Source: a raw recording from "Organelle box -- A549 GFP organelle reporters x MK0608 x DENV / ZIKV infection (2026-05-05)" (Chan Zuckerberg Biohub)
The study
Live human A549 lung adenocarcinoma cells carry one GFP organelle marker and one mCherry virus reporter. Wells combine no infection, dengue or Zika virus with the antiviral MK-0608 (blocks viral genome replication) or its solvent DMSO.

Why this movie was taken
It is one of 16 fields of the uninfected, DMSO (vehicle) control; fields may overlap and are not independent replicates. Top left: GFP-SEC61B (endoplasmic reticulum), a maximum projection that may not span the cells' whole depth. Top right: label-free phase, one plane. Bottom left: mCherry pAL17, a ZIKV translocation sensor; from general knowledge, such sensors are anchored in the endoplasmic reticulum and enter the nucleus once the viral protease cuts them. Bottom right: merge, GFP green, mCherry magenta. Spinning-disk confocal, 0.353 µm per pixel, gamma 0.7, fixed contrast; the brightest parts can saturate. Only 4 frames, at 0, 6, 12 and 18 h after the first, so cells can move, divide or detach unseen. No correction for bleaching, drift or focus was added.

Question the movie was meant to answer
Without virus or antiviral, how do the endoplasmic reticulum marker, the sensor's distribution and the cells look over 18 h, as a baseline for the other wells?

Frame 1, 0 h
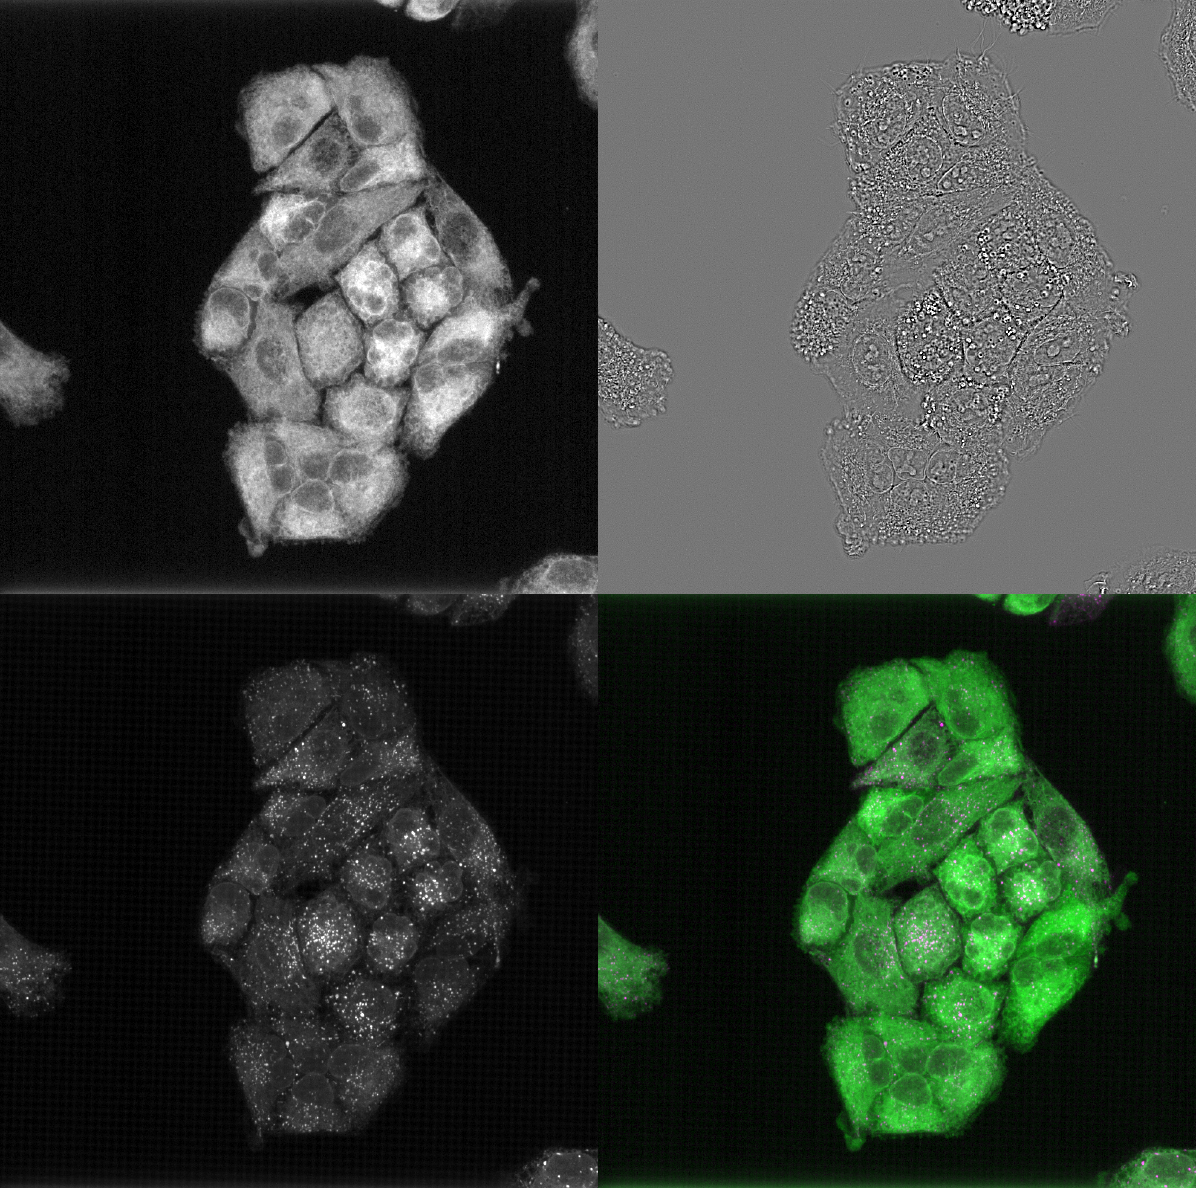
A549 cells, an epithelial line from lung adenocarcinoma, grow here as a cohesive island with open substrate around it. SEC61B is a subunit of the translocon, the channel that feeds new proteins into the endoplasmic reticulum (ER), so its GFP tag marks the ER sheets and tubules and the continuous nuclear envelope. The sensor should stay tethered to ER membrane until a flavivirus protease cuts it and frees mCherry to enter the nucleus, as a comparable ER-anchored reporter does (PMC9640912). With no virus and only DMSO, this well asks how far ER and sensor drift during ordinary growth.

At the start, the ER fills each cytoplasm and rims darker nuclei, and phase shows intact nuclei with nucleoli in granule-rich cytoplasm. Cells packed in the island's middle are compact and bright for SEC61B, probably partly because they are taller and the projection stacks more ER, and several have lobed nuclei; edge cells spread flatter. At the lower end, several nuclei crowd together, but thin clefts poor in ER and sensor partly separate their cytoplasms, so they probably belong to tightly apposed cells.

The sensor gives a dim haze, faint nuclear rims that fit ER anchoring, and bright puncta, most abundant in the central cells and already heaped beside the nucleus in some. Nuclei also show haze, mostly weaker than the cytoplasm's, which may be ER above or below them; none is clearly filled, as expected without protease. The puncta may be lysosomes, where mCherry keeps fluorescing (PMC3931630), or sensor aggregates; no marker here distinguishes them.

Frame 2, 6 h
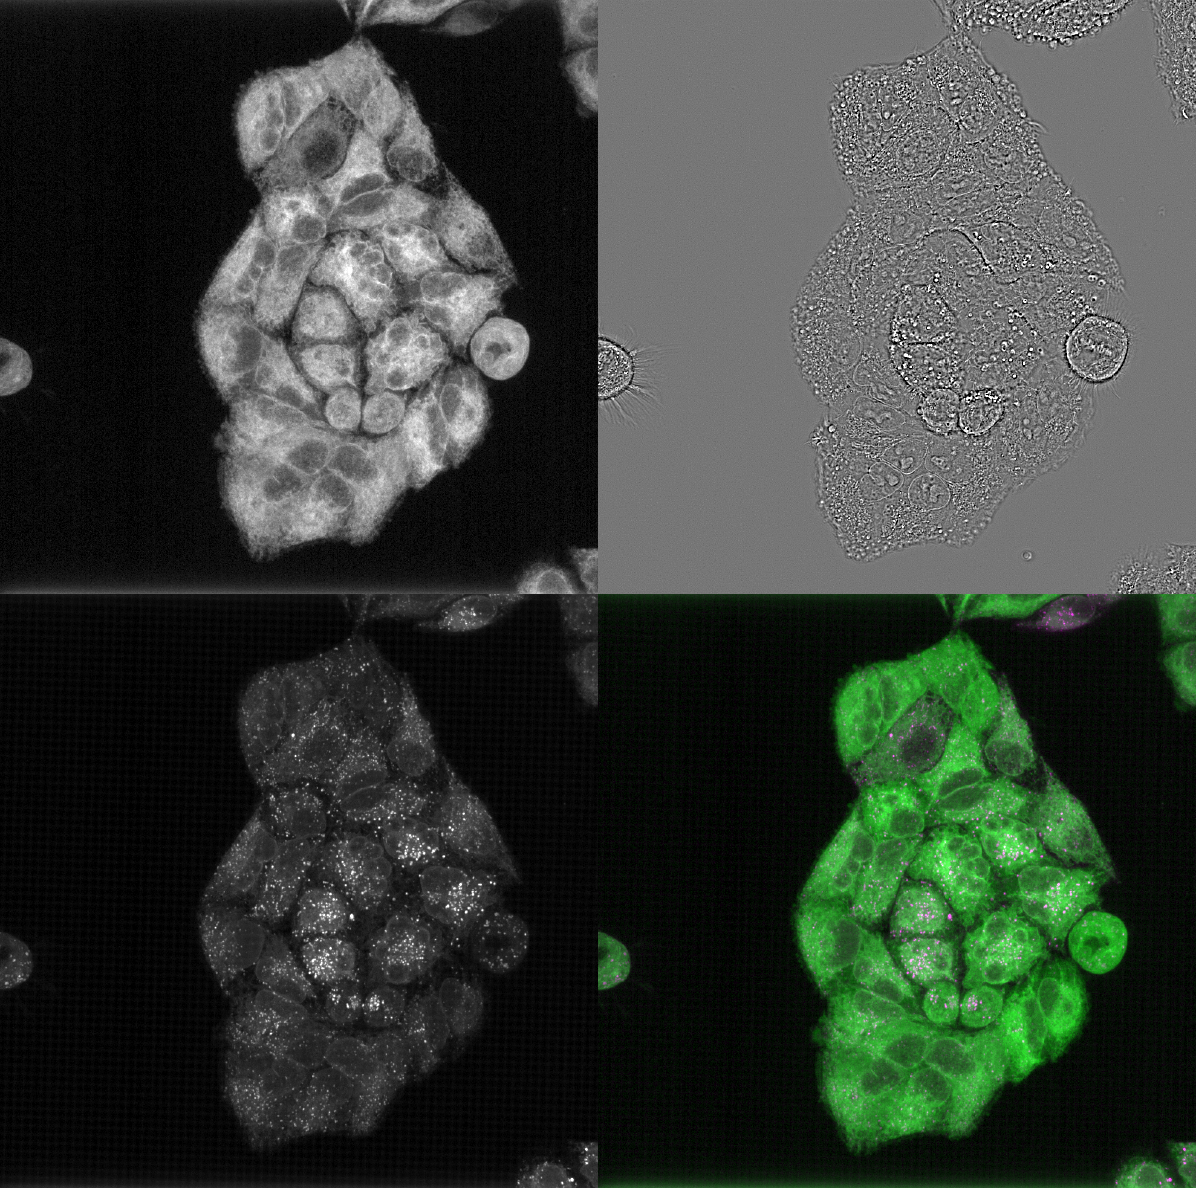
The island is proliferating, and division is visibly remodelling its ER. At its right edge a cell has rounded up in mitosis: phase shows a bar of condensed chromosomes, probably a metaphase plate, and SEC61B-labelled ER is excluded from that central patch, as expected once the nuclear envelope has broken down. The isolated cell to the left has also rounded, leaving retraction fibres, probably for mitosis too. Two small round cells touching inside the island look like new daughters; one punctum-rich cell sat there before, and each now holds a clump of puncta. Just above them, two punctum-rich cells share a straight border where one sat before, so puncta were probably partitioned at both divisions, though six hours went unseen. At the upper end, a cell with bright SEC61B and few puncta has probably divided as well: two narrow nuclei now face each other across a straight border, and both cells keep that labelling.

Elsewhere the cells have spread and closed the internal gap, and the island's upper tip now touches a neighbour through a thin process. Around the lower nuclei, dim lines in the sensor signal still partly separate the cytoplasms, favouring apposed cells over one multinucleate cell. The sensor remains in cytoplasm, puncta and nuclear rims, filling no interphase nucleus; mitotic cells cannot be scored, having no intact nucleus.

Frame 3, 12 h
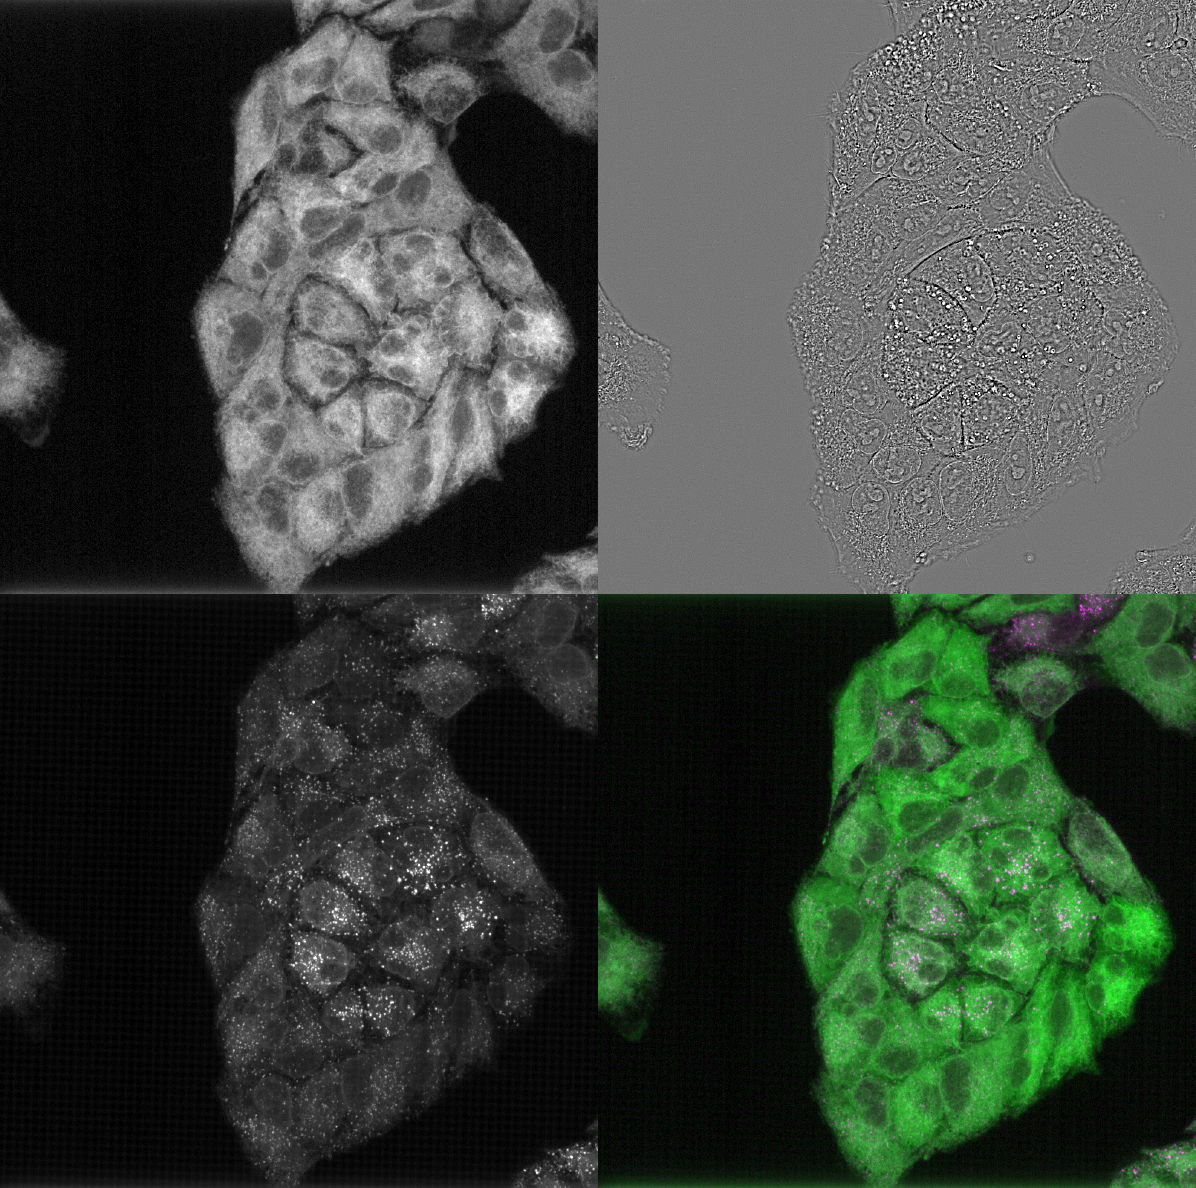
The island keeps growing, and its dividing cells are rebuilding interphase ER. The two small round cells inside it have flattened into a punctum-bearing pair with a straight shared border and SEC61B-rimmed nuclei, supporting their reading as daughters. At the right edge, two SEC61B-bright cells with intact, lobed nuclei lie near where the metaphase cell was, probably its daughters, though the division went unseen; both carry few, faint puncta, as that mitotic cell carried fewer than its central neighbours. The isolated cell has respread, but whether it divided is unclear at the field edge. The thin contact with the upper neighbours has broadened into a continuous sheet, probably through spreading and migration.

The sensor still fills no interphase nucleus. Its puncta lie beside the nucleus in several central cells, much as they did before, so this arrangement is a standing feature of punctum-rich cells and not a new response; it fits lysosomes but also aggregates. One upper neighbour has a strong sensor signal and almost no SEC61B, so the transgenes vary independently even without infection.

The lower nuclei have moved apart, with faint boundaries between some, which again fits separate cells.

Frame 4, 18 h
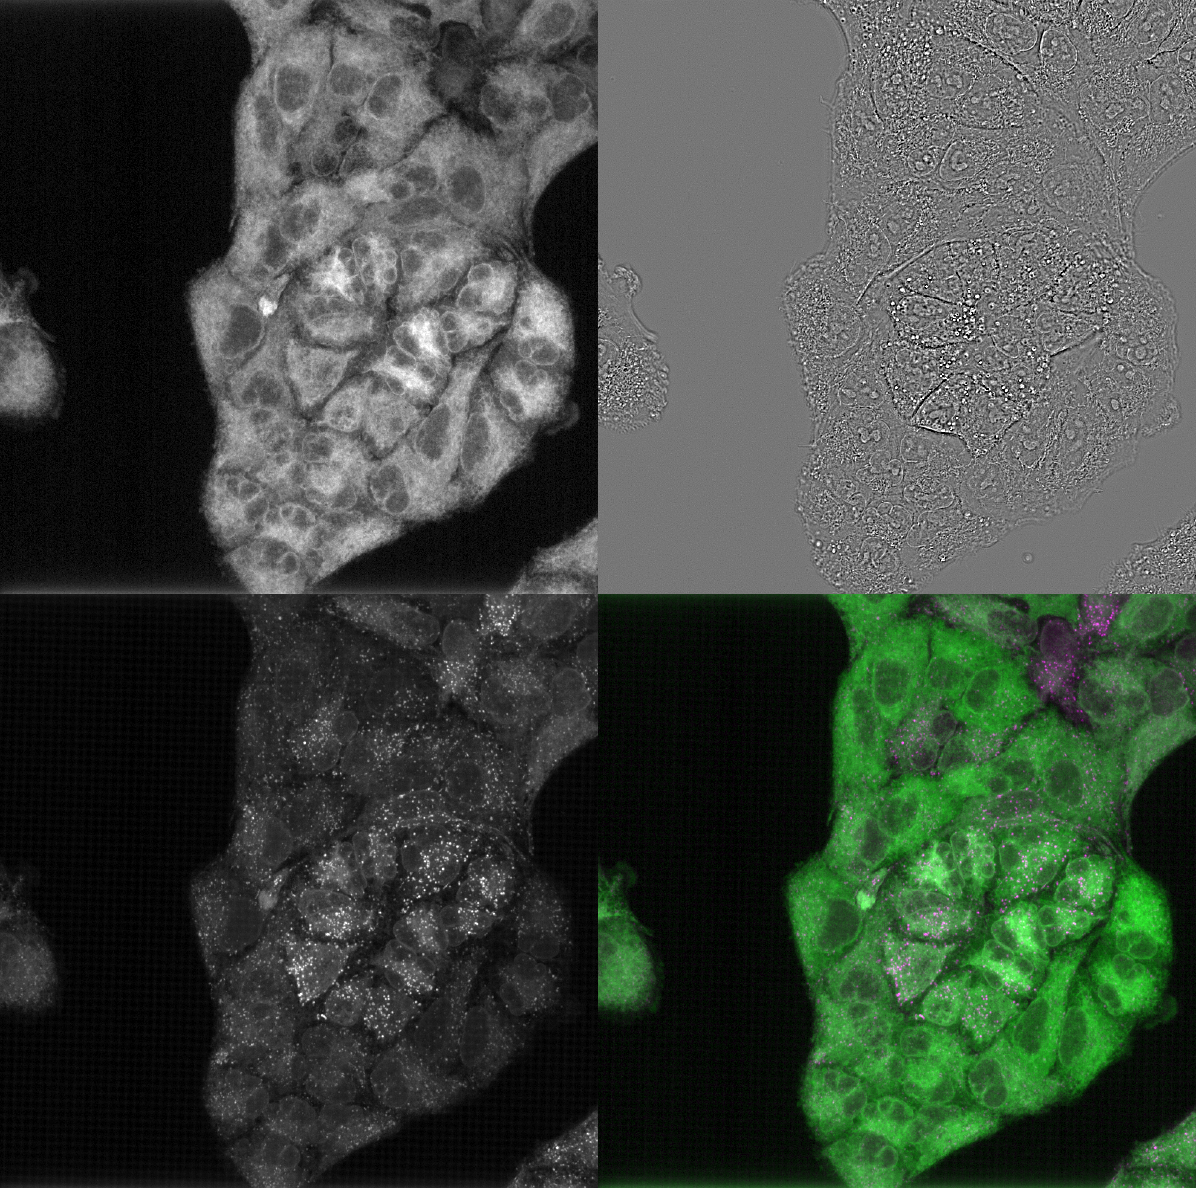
Division continues, now mostly among the packed, punctum-rich central cells. At three sites where one cell sat at 12 h there are now compact pairs with small, lobed, ER-rimmed nuclei, probably daughters rebuilding interphase ER, though no mitosis was caught; punctum-rich central cells have thus gone from eight to eleven. Peak SEC61B rises clearly above the parent's in one pair and in one cell of another, but hardly in the third, and only returns to the level of the compact cells at 0 h. It probably reflects crowding of ER in small, tall cells rather than new ER synthesis. Those early compact cells had similar lobed nuclei, and the three dividing cells trace back to them, so they may themselves have been recent daughters. The probable right-edge daughters still have lobed nuclei, so the lobing can outlast division by hours. At the lower end, small lobed nuclei have also appeared, possibly after further unseen divisions.

Puncta appear in cells of all three pairs, fitting inheritance, while the older central pairs remain punctum-rich. The upper neighbours have merged further with the island, narrowing the open bay.

No interphase nucleus is clearly filled by sensor: in the strongly expressing upper cell, phase outlines the nucleus and its sensor haze stays weaker than the cytoplasm's. Over 18 h the baseline is thus growth, ER variation, lobed nuclei and cytoplasmic puncta; neither bright ER nor puncta alone indicates infection.

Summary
These uninfected A549 cells formed a growing epithelial island whose ER, marked by SEC61B, was repeatedly reshaped by division. At 0 h, ER filled the cytoplasm and rimmed the nuclei, with compact, SEC61B-bright central cells surrounded by flatter ones. At 6 h, a right-edge cell was in probable metaphase, its ER excluded from condensed chromosomes, and two small round cells inside looked like new daughters; two further pairs stood where single cells had been. By 12 h, the round pair had flattened, with ER-rimmed nuclei, and the island's thin contact with its upper neighbours, first seen at 6 h, had broadened. At 18 h, three compact central pairs probably reflected further divisions: the punctum-rich central cells numbered six, eight, eight and eleven. Cells covered about 34% of the field at first and 56% at the end. The sensor stayed mostly as haze and puncta, with faint nuclear rims at all times, consistent with ER anchoring. Puncta sat beside some nuclei from the start, with no clear change. No wave of death appeared, though cells could have been lost between frames.

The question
The movie answers partly. All four frames show ER filling the cytoplasm and rimming interphase nuclei, with local brightening in compact cells at 0 h and again at 18 h. Median SEC61B signal over the cells fell by about 16%, through flattening or bleaching, while the sensor's median changed little. Nuclei carry faint sensor haze, mostly weaker than the cytoplasm's, but none is clearly filled; in the strongly expressing upper cell at 18 h, nuclear haze is about 0.7 of its cytoplasm's. Two other fields of this well also lack filled nuclei, whereas in two Zika-infected DMSO fields many nuclei fill by 12 and 18 h; two measured at 18 h were about seven times brighter than their cytoplasm. Those infected fields begin with similar haze and puncta, so nuclear filling separates them from this baseline and puncta do not. Four frames without untreated wells cannot give the false-positive rate or isolate any DMSO effect.

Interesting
Many nuclei are lobed: in compact central cells already at 0 h, in probable daughters at the right edge (12 and 18 h), and in central and lower cells at 18 h. Slow reshaping after mitosis is plausible; chromosome missegregation or lasting nuclear-envelope folds could also explain it. Lobed nuclei are common in infected fields too, so shape alone does not report infection. Confidence is high for the lobing, moderate for a link to mitosis. Imaging lamin and chromatin every few minutes would distinguish these.

Punctum-rich cells stay largely central at every time, behind sharp phase borders and beside elongated neighbours. They may be a clone inheriting high sensor load, or crowding may alter its turnover; their repeated division into punctum-rich pairs fits inheritance. Confidence is high for the pattern, low for the cause. Lineage tracking, LysoTracker and a lysosomal-protease inhibitor would help.

A small, intensely SEC61B-bright body, about 5 µm across, with some sensor signal appears near the island's left side at 18 h. It ends a thin, punctum-bearing strand where a narrow part of a cell with puncta lay at 12 h, which favours a retracted, ER-packed process over a dying cell's fragment. Confidence is low on identity. Z-stacks, frequent imaging and a caspase reporter would test it.

